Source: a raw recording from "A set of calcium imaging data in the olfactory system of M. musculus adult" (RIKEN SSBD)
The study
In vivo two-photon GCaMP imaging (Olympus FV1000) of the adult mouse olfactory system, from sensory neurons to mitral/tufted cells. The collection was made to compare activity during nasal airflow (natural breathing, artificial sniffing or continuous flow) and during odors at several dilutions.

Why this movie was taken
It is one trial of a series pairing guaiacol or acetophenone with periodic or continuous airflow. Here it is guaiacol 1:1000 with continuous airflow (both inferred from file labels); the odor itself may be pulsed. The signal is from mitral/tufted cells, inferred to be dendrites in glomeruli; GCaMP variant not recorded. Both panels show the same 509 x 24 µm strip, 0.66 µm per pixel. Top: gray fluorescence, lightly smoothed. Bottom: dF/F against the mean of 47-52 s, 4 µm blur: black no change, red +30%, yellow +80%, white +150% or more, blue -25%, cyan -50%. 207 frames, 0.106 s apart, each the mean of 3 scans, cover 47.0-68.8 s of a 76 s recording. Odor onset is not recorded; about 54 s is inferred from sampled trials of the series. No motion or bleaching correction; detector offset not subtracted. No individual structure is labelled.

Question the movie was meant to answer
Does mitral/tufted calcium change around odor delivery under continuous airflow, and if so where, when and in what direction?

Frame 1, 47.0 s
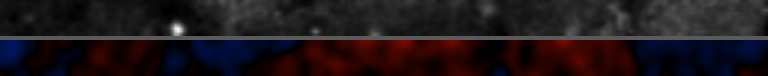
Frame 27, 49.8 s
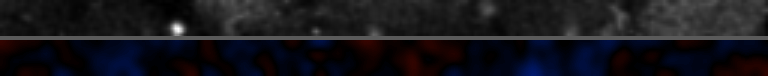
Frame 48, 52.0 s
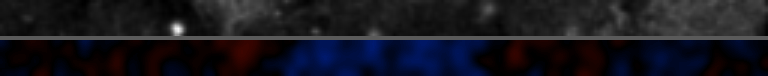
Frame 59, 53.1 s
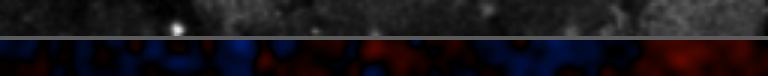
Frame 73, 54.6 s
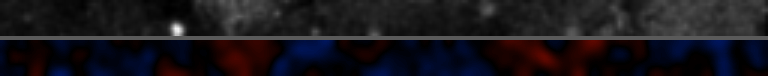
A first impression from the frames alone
Spontaneous opposition of centre and far neuropil prefigures their opposite odor responses. Seen: in several sampled pre-odor frames the two regions deviate in opposite directions. The centre is up and the far neuropil down at 47.0 and 49.4 s; the centre is down and the far neuropil up at 51.3 and 52.5 s. During the guaiacol train the centre is strongly up and the far neuropil down. At 68.1 s the centre is slightly down and the far neuropil up. The notes treated the pre-odor swings as unrelated noise. Inference: a standing antagonism, from lateral inhibition or opposite coupling to airflow, may exist at rest and be amplified by odor, so spontaneous activity could predict which territories odor suppresses. Against it, at 53.1 s both are slightly up, the swings are only about 10%, and tilting of the tissue through focus could also give opposite signs.

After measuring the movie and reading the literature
No resting opposition seen between two bulb regions
Two patches of a mouse's olfactory bulb that an odor pushes in opposite directions showed no opposition beforehand in any of six recordings, and the apparent seesaw came from the handful of still frames that were shown.

Three tests the claim needs could not be done: axial tissue motion cannot be measured, no airflow trace exists, and the earlier 47 s of each recording are not in the files. Every baseline here is 7 s from one field of view.

The question was whether two patches of mitral/tufted signal, a centre that guaiacol excites and a far neuropil that it suppresses, already oppose each other before odor.

The quoted frames are right. At 47.0 and 49.4 s the centre is up and the far neuropil down; at 51.3 and 52.5 s this reverses. The swings are coherent within each region, and the odor responses are opposite, +720% and -11%.

The pattern does not survive use of every frame. Over 67 frames the correlation is +0.06, with opposite signs in 52% of frames. In none of 6 trials is the zero-lag correlation negative: 0.06, 0.05, 0.02, 0.39 under continuous airflow and 0.52, 0.32 under periodic airflow. The continuous mean, 0.13, lies within its null, so neither opposition nor co-variation is established there. An injected correlation of -0.5 would have been found in at least 90% of runs in each continuous trial, but in only about half in the periodic ones.

Excerpting accounts for the impression. The 15 pre-odor stills give -0.33 and the other 58 frames +0.19. Such a draw is uncommon: 2-3% of random sets are as negative, and how stills were chosen is unknown. Averaging three scans to 0.106 s could hide opposition faster than about 5 Hz; it would not make slow opposition. Display blur is far smaller than the distance between regions.

Some measurements lean the other way. The slow component is negative in 3 of 6 trials, within wide nulls. Resting correlation with the far neuropil is negatively related to odor excitation across columns in 5 of 6 trials, strongly in 3; this lacks a null and does not show opposition. A weak or slow antagonism therefore remains possible. Subtracting the regional mean makes the correlation negative in 5 of 6, but that follows from the arithmetic.

The far neuropil is suppressed in 6 of 6 odor trains on average, although under periodic flow it first rises by 25-34%. The cause of suppression is untested. The nearest opened paper, PMC11908152, already describes excited and suppressed mitral/tufted glomeruli together during odor; PMC6367436 finds strong lateral inhibition scarce. The source paper could not be found. Nothing positive is left as new.

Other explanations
Standing lateral-inhibitory antagonism: for, the stills and the odor signs; against, zero-lag r near 0 or positive in 6 of 6. Weak (|r| below about 0.3) or slow (seconds) antagonism is not excluded. About 5%. 
Opposite coupling to airflow: periodic trials give r +0.52 and +0.32 at zero lag, against it, though neither exceeds its own phase-randomised null. No airflow trace exists. About 2%.
Tilt/focus: lateral shift SD 0.02-0.07 source px; regression of shift and bright-spot signals leaves r +0.03 here. Axial motion cannot be measured from these files; it could hide a relation as well as create one. About 2%.
Global-mean normalisation: manufactures negative r, a trap for the proposed test, but the dF/F shown was not normalised that way.
Real but brief opposition near 48.8-49.8 s: not excluded; same-sign episodes are equally visible near 51.7 and 53 s.

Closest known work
Nearest: PMC11908152 (passages opened): two-photon imaging of mitral/tufted glomeruli in awake mice; increasing excitation goes with more suppression in subsets of glomeruli. Same: excitation and suppression together during odor. Differs: no resting-opposition claim in the passages read.
PMC6367436 (passages opened): optogenetics and electrophysiology; strong lateral inhibition scarce, about 5% of surrounding glomeruli on average, though highly variable between neurons. 
PMC3610170 (passages opened): sniff bursts correlate with whole-bulb responses in awake mice, even in clean air; resembles co-variation under periodic flow here, but with natural sniffing.
PMC3166066, PMC4801895: abstracts only. 
Left as new: nothing positive; only a null for one pair of territories in one series.

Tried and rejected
Lags -5 to +5: most negative here -0.31 at lag 4, +0.15 in movie 14; periodic trials reach -0.48 and -0.55 at about half a cycle, expected for a shared rhythm. 
Slow component: -0.19, 0.07, -0.04, 0.64, 0.56, -0.29 (trials 13, 14, 9, 10, 11, 12); no consistent sign, nulls too wide to decide.
Resting r as predictor of odor sign: with C, rho 0.47, -0.58, 0.28, -0.55, -0.37, 0.09 across columns, unstable. With Far, rho -0.65, -0.66, -0.61, 0.10, -0.03, -0.23: negative in 5 of 6 and strong in 3, which goes in the direction of the first reader's idea (columns less coupled to Far are excited more). Columns are not independent, no null was run, and it is not opposition between C and Far; left untested. Columns suppressed by odor have mean resting r with C of +0.04 to +0.49, never negative on average; these columns include Far itself. 
My first draft cited -0.59/-0.63 within the guaiacol trains as a positive control for opposition; withdrawn, since a check shows a phase lag within the null. The injection test is the remaining control.
My first draft also compared 13 stills only; the 15-still set is added.

